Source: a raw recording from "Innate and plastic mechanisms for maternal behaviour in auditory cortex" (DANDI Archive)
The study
The authors image calcium in excitatory or inhibitory neurons of the auditory cortex of female mice during pure tones, recorded pup calls, and calls morphed to be faster or slower. They ask how much of the cortex's sensitivity to pup calls is innate, and how experience with pups and oxytocin affect it.

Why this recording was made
Mouse NV25 (C57BL/6), a virgin female co-housed with a mother and litter and tested for retrieval every 12 hours, was imaged at several stages; this one is 24 h after she first retrieved pups. Pure tones in half-octave steps were played; sound times are not stored. In vivo two-photon imaging, one grey panel: a calcium indicator (type not recorded) in inhibitory neurons, brighter as calcium rises with firing. The clip is raw frames 954-1187 of 1450, about 0.26 s apart, 0 to 58.62 s. A running mean of 5 frames (1.3 s) and 1.1 px smoothing blur fast changes and fine detail; fine flickering grain is photon noise. Contrast is fixed (gamma 0.85). Motion and bleaching are not corrected, scale is not recorded, and the view may be rotated or mirrored.

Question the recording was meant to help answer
Do inhibitory neurons change in brightness while tones are played, and if so which ones and when? Without sound times, no change can be tied to a particular tone.

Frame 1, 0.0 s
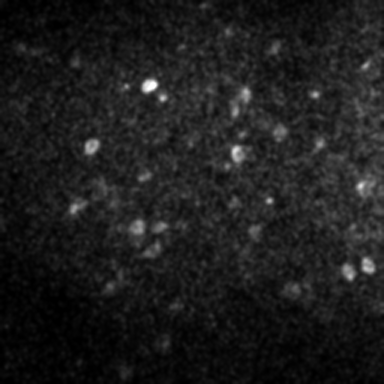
These are inhibitory (GABA-releasing) interneurons of the auditory cortex, the sparse minority that restrains the surrounding excitatory cells, and a few dozen stand out here as scattered cell bodies. The excitatory neurons between them are presumably present but carry no indicator; the faint haze there probably comes from labelled neurites and out-of-focus cells. When an interneuron fires, voltage-gated channels admit calcium, the indicator brightens within a fraction of a second, and the signal then decays as pumps and buffers clear the calcium. In other work, cortical interneurons receive tone-driven input from thalamus and local excitatory cells, often with broad tuning, and their inhibition shapes which sounds excitatory cells pass on. Here tones probe that sensitivity one day after this virgin first retrieved pups.

At this moment the cells differ widely in resting brightness. Several show a bright rim around a darker centre, as expected when indicator stays in the cytoplasm and out of the nucleus, a sign of healthy cells. One compact soma is far brighter and filled throughout; it may be firing, or it may simply hold more indicator, perhaps including in its nucleus. A single frame cannot separate calcium from expression or focal depth, so this is only the baseline for later changes.

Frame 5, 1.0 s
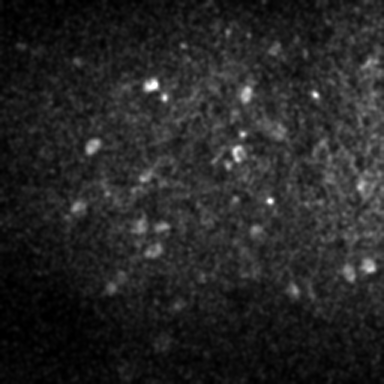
Calcium probably rises together in many thin dendrites and axons: the meshwork of fine neurites brightens over the last half second, most strongly in the half of the field that already had more haze. A few compact profiles share the rise, including a small lateral soma, a spot near the ring-shaped cell, and a soma low on the hazier side. Most cell bodies do not. Synchronous input, perhaps from a tone, could do this, because many neurites sum in the haze even when few labelled somata fire strongly. In another tone recording from this mouse at the same stage, neurites and dendrites light up in the same way while soma outlines hold still.

The tissue also slips sideways by a small fraction of a soma width, and one soma of a close pair fades almost away, so some change in depth is mixed in. However, new thin outlines need not mean a new slice: a dendrite too dim to see at rest becomes visible when calcium fills it.

The brightest interneuron dims slightly over the same interval, so its decline cannot be read simply as calcium clearance. If the neurite signal decays while most outlines hold, activity becomes the likelier cause.

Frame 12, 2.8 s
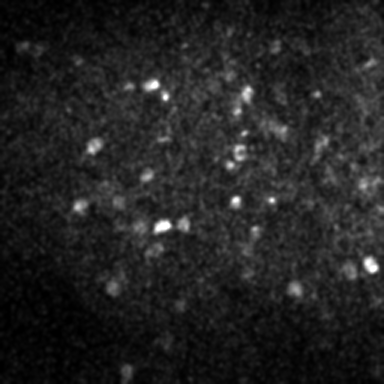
Calcium in the neurite meshwork is probably clearing. The haze peaks near 1.5 s and is almost back to its starting level by 2.6 s, a fall of about a second, and the thin process beside the ring-shaped cell fades with it. Most somata keep their outlines through this rise and fall, which now favours synchronous neurite activity over a passing slice.

A second group of interneurons then climbs as the haze decays. One soma in the lower-central group goes from faint to among the brightest, the soma beside it appears, a small central interneuron fills in, and one of the lateral pair brightens while its partner dims slightly. Delayed firing after the neurite response is possible, for instance as inhibition between interneurons lifts. However, all the cells start to slide sideways together after about 2 s, so a change of depth may contribute to these later rises more than to the haze. Averaging stretches even a sudden step over 1.3 s, so the gradual climb is no guide to kinetics. Decay with stable outlines would support firing.

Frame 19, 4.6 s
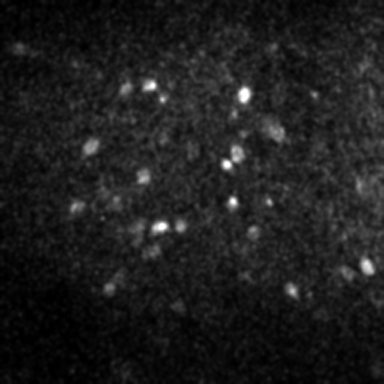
The imaged slice of the interneuron network slides sideways between about 3.3 and 4.1 s, the largest movement so far, and probably shifts a little in depth. The neurite haze does not rise with it, so tissue movement by itself does not brighten the meshwork. The dark, presumably nuclear, centre of the ring-shaped interneuron fills in as its rim dims, as if the focal plane moved from mid-nucleus toward a cap of cytoplasm. A soma near the top of the central column becomes compact and bright.

Three interneurons may be ending a burst. The small central one peaks near 3.4 s, and the lower-central soma and its neighbour peak near 3.0 to 3.3 s; all three are dimmer by 4.6 s. Calcium clearance would produce this, but their peaks fall during the slide, so depth could too.

The small soma touching the ring-shaped cell is also a candidate for calcium entry. It is already brightening by 3.3 s, while its neighbour's ring is still intact, and it stays bright to 4.6 s.

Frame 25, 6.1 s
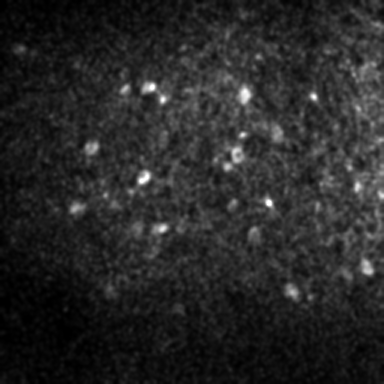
The neurites are probably taking up calcium together a second time. The meshwork starts to brighten on the hazier side at about 5.6 s, roughly 5.1 s after the first rise began, and small spots near the ring-shaped cell emerge with it. Before this the ring-shaped cell has already regained its dark, presumably nuclear, centre, so the tissue had largely settled after its slide. A repeated sound would suit a second synchronous event, but sound times are not stored, and arousal or a body twitch could also drive cortical neurites.

The left-central interneuron brightens sharply in the last half second, with the neurites, and is a good candidate for calcium entry. It first shows as a crescent around a darker centre, so a small depth change is not excluded.

The small soma touching the ring and the small central interneuron dim over the same half second while the ring persists. Calcium may be clearing after their earlier rise, or other interneurons may be inhibiting them; the new spots beside the ring suggest neurites filling with calcium rather than a new slice.

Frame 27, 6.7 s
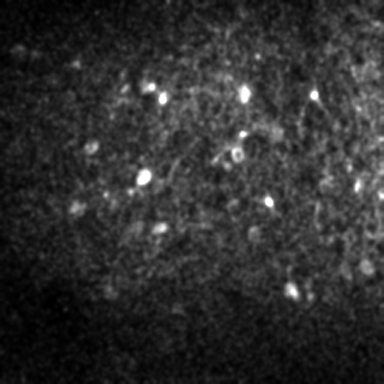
The interneuron network is now near the peak of a synchronous calcium response. The neurite haze is highest at 6.7 s, 5.1 s after its first peak, and is about double its level a second earlier. Dendrites light up with it: one small lateral soma, separate from the lateral pair, brightens and shows two processes leaving its lower side, and the spot beside the ring-shaped cell extends into a process running past that cell. These are probably dendrites that were already in the plane but too dim to see, because the ring-shaped cell keeps its dark centre and position throughout.

Only some somata join. The left-central interneuron fills and reaches display saturation, and the lateral soma, a small spot below the ring, one of the upper cluster and a soma low on the hazier side rise too. In the same moment the small soma touching the ring and the small central interneuron are near their dimmest. Such a mixture suits selective recruitment, perhaps with inhibition of other interneurons. The whole field slips slightly, so a tone-triggered twitch may accompany the response; in other work, tones evoke whole-body twitches in mice (PMC13326863).

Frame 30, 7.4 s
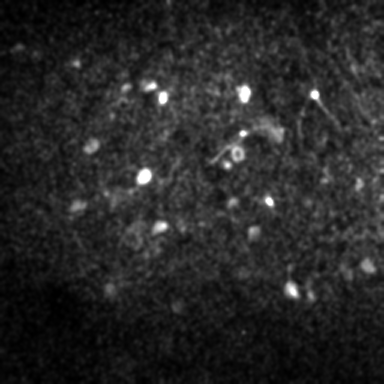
Calcium is probably clearing from the neurite meshwork while it lingers in the most strongly activated cells. The haze loses more than half of its rise between 6.7 and 7.4 s, one of the fastest changes so far. The two dendrites of the lateral soma stay visible and become easier to trace as the surrounding haze falls. The process past the ring-shaped cell also sharpens, with a faint curved band beyond the bright spot, suggesting one continuous neurite. The ring-shaped cell keeps its dark centre, so a new slice is not needed to explain these changes.

The left-central interneuron stays bright with its outline unchanged. It shows no decay yet, but display saturation could hide one. A soma should clear more slowly than thin neurites, which have more membrane for their volume, so its longer signal fits calcium entry.

The small soma touching the ring begins to brighten again as the haze falls. It could be released from inhibition or returning to focus.

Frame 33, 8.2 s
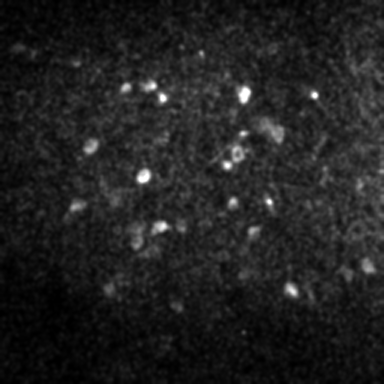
The network response is ending as calcium clears. The neurite haze is back near its resting level by about 8 s, and the lateral soma's dendrites and the process beside the ring-shaped cell fade. The left-central interneuron now dims too, about a second later than the haze, while it keeps its position and nearly its outline, and a slightly darker interior re-emerges. A fast rise followed by a slower fall suits an indicator transient, and indicator excluded from the nucleus would show again once the brightness drops below display saturation. A small depth change could still restore part of that darker interior.

A rounded, ring-like profile emerges near the lower-central soma, so slow drift in depth has not stopped. The small soma touching the ring and the small central interneuron brighten gradually. They do so after the neurite response rather than with it, perhaps as inhibition lifts. The curved band beyond the bright spot breaks into patches, which is compatible with a fading neurite or with out-of-focus somata.

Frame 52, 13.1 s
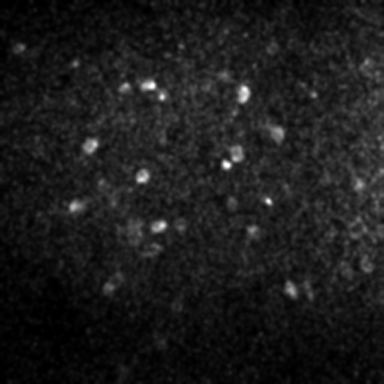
The small interneuron touching the ring-shaped cell probably sustains firing. It brightens from 8.2 to about 9.5 s and stays bright to 11.5 s, while its neighbour keeps its ring and dark centre, so a large depth change is unlikely over that stretch. One member of the upper cluster rises over the same second, holds to about 10.5 s and has fallen by 12 s, and a soma low on the hazier side brightens again near 9.7 s. Shared input could hold these cells up together, but display saturation hides the shape of the touching cell's plateau.

The left-central interneuron keeps dimming until about 10.8 s, as expected while calcium clears slowly after a strong burst. Its darker interior is clearer by 13.1 s.

No neurite response occurs near 11.8 s, one 5.1 s interval after the last. If sounds pace these events, not every sound drives this patch.

From about 12 s the slice is probably shifting slightly: the ring-shaped cell's centre fills as its rim dims, and an elongated ring-like profile sharpens below the lower-central soma.

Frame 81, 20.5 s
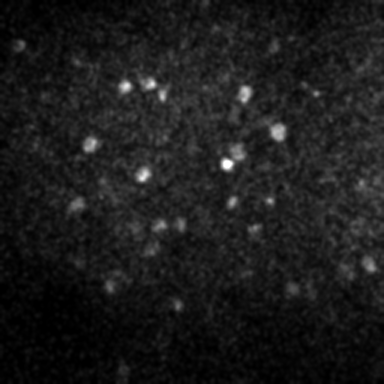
The small central interneuron, which lies beside the bright spot below the ring-shaped cell and first brightened near 3 s, now shows a strong calcium transient, probably from a burst of firing. It is faint until 15.6 s, is one of the brightest cells by 16.9 s, holds to about 18.7 s and has largely faded by 20.5 s. The rise coincides with a very small increase in neurite haze near 16.6 s, which fits the 5.1 s spacing of the earlier network responses, so a sound that barely engages the neurites might still drive this cell. The ring-shaped cell keeps its dark centre through the rise, arguing against a large depth change.

The fall is less secure. After drifting slowly for several seconds, all the cells slide back together by a fraction of a soma width between about 18.5 and 20.5 s, and the ring blurs.

The interneuron touching the ring brightens over the same rise but stays bright, saturating the display. A lower-central neighbour peaks near 18.3 s, and one of the upper cluster rises sharply to 19.5 s; the latter comes during the slide. These staggered changes could include separate activity.

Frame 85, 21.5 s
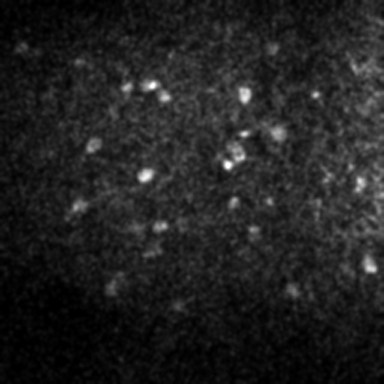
The neurites are probably starting another synchronous calcium response. From about 21.0 s the meshwork brightens and sharpens on the hazier side, 15.4 s after the rise near 5.6 s, which is three intervals of 5.1 s. The left-central interneuron brightens and fills with it, as it did in that earlier event, and a compact profile, probably a neurite segment, lights up between the ring-shaped cell and the large round soma. The recurrence of the same cells on the same spacing is hard to explain by random drift and suggests a paced input such as the tones.

The tissue is still settling after its slide. Cells far from the hazy side slip toward it while those nearer barely move, so the field may be deforming, and the ring-shaped cell regains a dark interior as it comes back into focus. The large round soma dims and blurs, which movement or brighter surrounding neurites may explain.

The interneuron touching the ring dims as the neurites brighten, again opposite to them. Inhibition, calcium clearance after its long bright period and a change of focus all remain possible.

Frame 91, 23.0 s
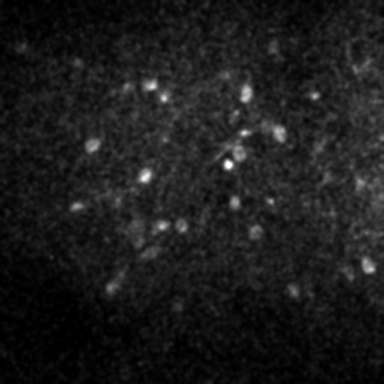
The interneuron network passes the peak of this calcium response and begins to clear it. The neurite haze is highest near 22.0 s, and the haze and a soma within it fade mainly after 22.3 s. A thin process past the ring-shaped cell strengthens, is clearest around 22.3 to 22.5 s and then weakens. It lines up with the bright compact profile, which supports reading that profile as part of the same neurite, filled with calcium for about a second.

The left-central interneuron stays bright until about 22.5 s, then dims and becomes more crescent-like. The same rise and fall came near 6 to 8 s with the same neurite response, which strengthens the reading of a burst and clearance. One of the upper cluster and the lateral soma also rise and fall with it. Focus may still add to the outline changes, because rounded profiles with darker centres emerge in the lower-central group.

The small interneuron touching the ring becomes round and remains very bright, so it has not cleared its calcium. Continued firing or high indicator content could explain it.

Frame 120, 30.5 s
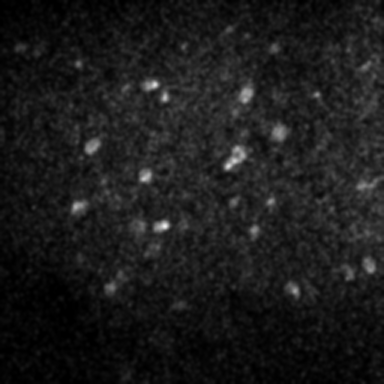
The small central interneuron below the ring-shaped cell fires again, probably in a short burst. This is the cell that had a longer transient near 17 to 19 s. It brightens from 23.0 s to a peak near 25.4 s, is fading at 26.6 s and is dim by 27.9 s, while the ring-shaped cell keeps its dark centre and position. The event does not fit the 5.1 s spacing of the neurite responses, so it may be spontaneous. A small spot beside it rises and falls nearly in step. Shared input could drive both, if the spot is a separate cell rather than a neurite, but so could a local depth change. The interneuron ends dimmer than it began, so some drift is likely.

The process past the ring and its compact profile weaken together by 25.6 s, as expected when calcium clears from one neurite. The left-central interneuron also dims early and regains a darker interior. No neurite response follows near 27.1 s, the next expected time.

The soma touching the ring dims by about a quarter from 26 to 30 s. By 30.5 s it elongates toward its neighbour, and that shape change points to a slightly new slice as well as possible calcium clearance.

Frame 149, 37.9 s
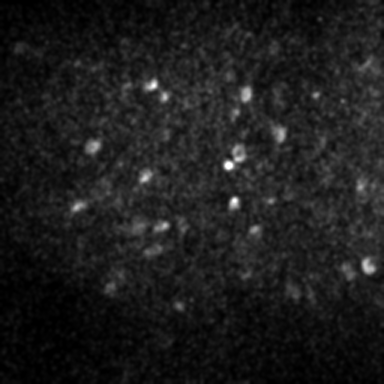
The small central interneuron below the ring-shaped cell probably fires in two further bursts, together with the interneuron touching the ring. Both start to brighten by 31.7 s, are brightest between about 32.5 and 33.0 s, fall back (the central one by 34.0 s, its neighbour more gradually to 36.6 s), then rise sharply by 37.9 s. The central cell has now risen and faded several times, as expected of repeated calcium entry and clearance, and shared input could recruit both cells. Both rises come close to multiples of 5.1 s after the earlier neurite responses, and the first has a slight rise in haze with it. A sound that drives these cells while hardly engaging the neurites is possible, but two events cannot establish it.

Depth is not excluded. The ring-shaped cell's dark centre is clear at 31.7 s, and a soma at the hazier edge also changes in outline and brightness. Yet at 33.0 s the ring is dim and blurred while both small cells stay bright, so they do not simply follow its focus. The spot beside the central cell is dim at 33.0 and 37.9 s, which weakens the earlier idea that they share input. Most other interneurons show no matching rise.

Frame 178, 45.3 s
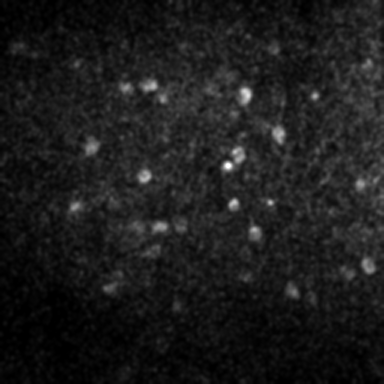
The neurite network responds again near 42.5 s, more weakly than before, and the left-central interneuron probably takes up calcium with it. From about 41.7 s the haze rises, the process past the ring-shaped cell and its compact profile sharpen, and the left-central cell brightens and fills; it then dims to a rounded profile with a darker interior. The same sequence came near 6 to 8 s and 21 to 23 s, and all three fit the same 5.1 s spacing. A paced input followed by calcium clearance explains this better than drift, which has no reason to keep time, although the ring-shaped cell blurs somewhat and a small triggered movement may accompany it.

The small central interneuron peaks near 38.7 s, dims by 40.4 s, partly recovers at 41.5 s and dims again by 42.7 s, as the haze rises. The first fall suits calcium clearance. The spot beside it peaks near 42.9 s with the neurites, when this cell is dim, so the two probably receive different input. The interneuron touching the ring stays fairly bright and no longer tracks the central cell. A soma below gains a short process and a clearer outline by 45.3 s, so slow drift in depth continues.

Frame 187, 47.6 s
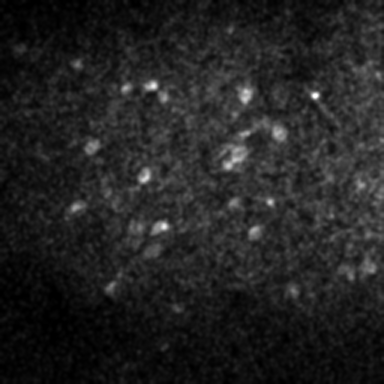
The small lateral soma, the one with two dendrites near 6.7 s, probably fires on its own before the network does. It brightens sharply by 46.1 s, while the neurites are only slightly up, and stays bright. Two dendrites become visible below it by 46.6 s, as expected when calcium spreads through its arbor; one then fades while the soma stays bright, which unequal calcium or a small change of depth could explain.

The next neurite response follows, mostly after 46.8 s and about 5.1 s after the last. The haze rises, a loop-like outline lights up against the ring-shaped cell, and the process and its compact profile between this cell and the large round soma emerge. The loop makes the ring look irregular, probably because neurites lying against it fill with calcium.

The interneuron touching the ring dims over the same change, and the small central interneuron fades while the spot beside it brightens, repeating their opposite behaviour at 42.7 s. Inhibition of these two cells during the response is possible, but calcium clearance and a shift in focus are not excluded. A soma at the hazier edge breaks up by about 46.6 s, so some movement is likely.

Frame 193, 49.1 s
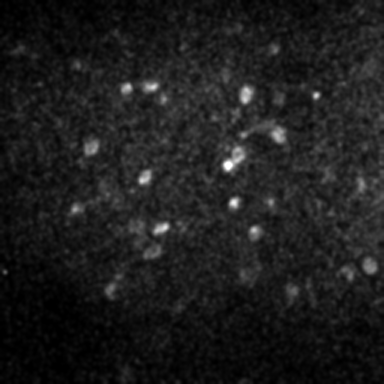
The neurite response peaks near 47.9 s and clears. As the haze fades, the loop-like outline against the ring-shaped cell resolves into thin strands, clearest near 48.4 s, that line up with the compact profile and a curved band reaching the large round soma. This looks like one dendrite of that soma, filled with calcium and then dimming as calcium is removed. It may be the band seen near 7.4 s, which came at the same stage of an earlier response. The ring-shaped cell shows its dark centre again once the strands dim.

The interneuron touching the ring brightens quickly to 48.4 s and stays very bright, while the small central one climbs steadily to 49.1 s and the spot beside it dims. Both cells dipped as the haze rose and recover as it falls, much as they did near 6 to 8 s. Release from inhibition followed by firing could produce this order, and the touching cell recovers while the strands are still visible, so returning focus is not needed to explain it. A hazier-edge soma becomes smoothly round over the same interval, so a small depth change probably contributes.

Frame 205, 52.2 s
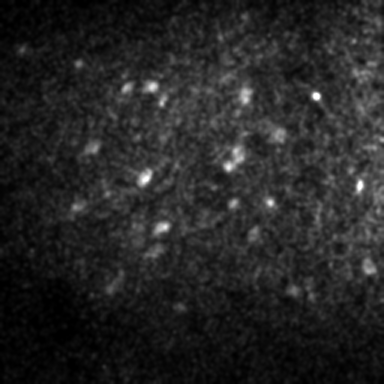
The interneuron network begins another synchronous response, strongest after 51.7 s and about 5.1 s after the last. The neurite haze rises on the hazier side, the left-central interneuron brightens and fills, and the spot beside the small central interneuron brightens again. The large round soma blurs and the ring-shaped cell loses its dark centre over the same moment. Brighter neurites over and around these cells could do this, and so could a small triggered movement.

Before this, the large soma's presumed dendrite fades by 50.2 s while the soma stays sharp, as expected when a thin dendrite clears its calcium.

The small lateral soma brightens again from about 50.4 s, before the haze, and its thin dendrite emerges by 51.2 s. It also brightened ahead of the previous response, so it probably fires partly on its own schedule.

The small central interneuron stays bright to 50.2 s, then starts dimming while the ring is still intact, as expected of calcium clearance. The touching cell dims only after 51.2 s, as the neurites brighten.

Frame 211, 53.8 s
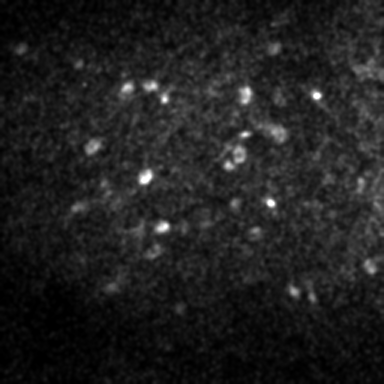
The interneuron network reaches the peak of its calcium response near 52.7 s and then clears it. The neurite haze stays high to about 53.0 s, and the compact profile and the strands beside the ring-shaped cell light up with it. After 53.2 s the haze fades and the large round soma's outline sharpens.

The left-central interneuron fills and brightens to about 53.0 s, saturating the display, with a thin process on the side away from the ring that then fades. A dendrite that lights up and dims with its soma is what a burst would produce. The spot beside the small central interneuron peaks near 53.2 s, and an elongated profile at the hazier edge peaks near 52.7 s and fades fast. The lateral soma is also at its brightest near 53.0 s. These cells responded together near 6.7 s and, more weakly, 22 s, so they probably share an input.

The small central interneuron is dim as the spot peaks, repeating their opposition, and the touching cell stays low. The ring-shaped cell regains its dark centre and the elongated profile narrows and breaks up, so a modest movement may accompany the response.

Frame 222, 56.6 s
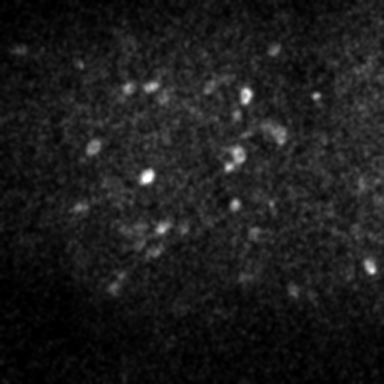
The left-central interneuron may now be taking up calcium in another burst. It dims to about 54.5 s, brightens and fills by 55.5 s, and is only slightly dimmer at 56.6 s. Unlike its earlier rises, this one comes while the neurite haze is low, about 2.8 s after the last network response, and while the ring-shaped cell is at its sharpest. The soma at the top of the central column rises and starts to fall with it, peaking near 55.5 s, and one of the lateral pair at the hazier edge brightens too. Shared input is possible, but so is a common shift in depth.

Calcium continues to clear elsewhere. The lateral soma and its thin dendrite fade together, and the spot beside the small central interneuron fades steadily, mostly before that interneuron brightens, so their opposition is not strictly simultaneous.

Slow drift probably persists as well. A small profile appears below the column soma, then weakens, while that soma gains a darker interior, and the ring-shaped cell's centre partly fills at the end.

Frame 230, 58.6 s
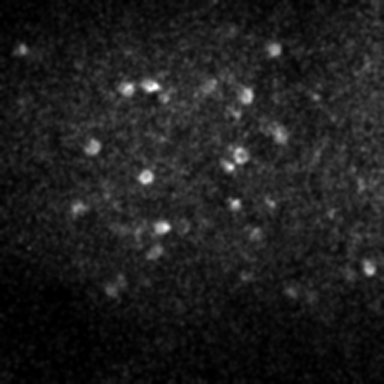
The interneuron network shows no neurite response near 57.9 s, when the 5.1 s spacing would place one, so the remaining changes are local. The ring-shaped cell dims and its centre fills by 57.3 s, and by 57.6 s the soma at the top of the central column narrows as a thin process extends from it through the site of the small profile seen at 56.6 s. That profile was therefore probably a piece of this soma's dendrite. After 57.9 s the process breaks into a faint patch, the ring sharpens again and the soma at the upper edge becomes larger and rounder, so slow movement through the focal plane probably continues.

The left-central interneuron stays bright to about 57.9 s, then dims quickly into a clear ring around a dark, presumably nuclear, centre. Calcium clearance after its burst would reveal such a ring, because display saturation hid the nucleus while the cell was bright. A cut closer to mid-nucleus would look the same, so the two cannot be separated here.

The lower-central soma brightens by 57.6 s and stays bright, and one of the upper cluster follows by 58.4 s. Firing could contribute, but both change outline, so neither is a secure response.

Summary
Cortical interneurons release GABA to restrain nearby cells. When they fire, calcium enters and the indicator brightens, then fades as pumps and buffers clear the calcium. Here the main event is a synchronous response that recurs at multiples of 5.1 s. Near 1.5, 6.7, 22, 42.5, 47.9 and 52.7 s the neurite haze rises for one to two seconds, dendrites light up and a subset of somata brightens. The left-central interneuron joins at 6.7, 22, 42.5 and 52.7 s. At 6.7 s the ring-shaped cell keeps its dark centre while the dendrites appear, so calcium explains this better than a new slice.

Other activity is more individual. The small central interneuron, beside the bright spot, rises at 15.6-16.9 s and fades by 20.5 s, peaks again near 25.4 s, and brightens near 32.5, 38.7 and 50 s. The interneuron touching the ring brightens from 8.2 to 9.5 s and holds to 11.5 s. The tissue also moves: it slides sideways near 3-4 s and 18.5-20.5 s, when the haze does not rise, and drifts slowly in depth, so single-cell changes remain less certain.

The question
Yes, in part. Interneurons do change in brightness, and many changes keep a regular beat. The best responders are the neurite meshwork, the left-central interneuron, the spot beside the small central cell and the compact neurite profile near the ring. Three other tone recordings, one from this mouse at the same stage and two from another mouse, show haze peaks at the same 5.1 s spacing and at the same phase of the recording clock. In the steadier one from this mouse, soma outlines hold still while dendrites light up. A pup-call recording from this mouse shows no such locking at that spacing. Presentation of the tones is therefore the likeliest pacemaker. This is an inference, because sound times are not stored, and no event can be assigned to a particular tone. Near 11.8, 27.1 and 57.9 s no neurite response occurs, as expected if only some tones drive this patch. Display saturation hides the size of the largest rises, and weak responses could be missed.

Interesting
1. Tones may drive the neurites directly, or through a twitch and arousal: in other work tones evoke whisking and whole-body twitches in mice (PMC13326863). I am confident that the events are paced and fairly confident that they are calcium, but unsure of the route. The sound log, pupil and body-movement recording, and a calcium-insensitive second fluorophore would separate these.

2. The small central interneuron and the one touching the ring tend to be dim or falling when the neurites respond strongly (6.7, 47.6, 52.7 s), and bright or rising near 16.9, 32.3 and 37.4 s, when the neurites barely respond. They may prefer other frequencies, or be inhibited by the responding interneurons. My confidence is low, because focus and a spontaneous burst near 25.4 s blur the pattern. Sorting responses by tone, then silencing one interneuron class, would test it.

3. The lateral soma shows two dendrites near 6.7 s and again at 46.6 s, each time as the soma brightens. Its small soma and few visible processes may hint at an interneuron subtype. I am confident that the processes belong to it, but subtype is a guess because one plane omits most of the arbor. A depth stack and later staining for parvalbumin, somatostatin and VIP would test this.

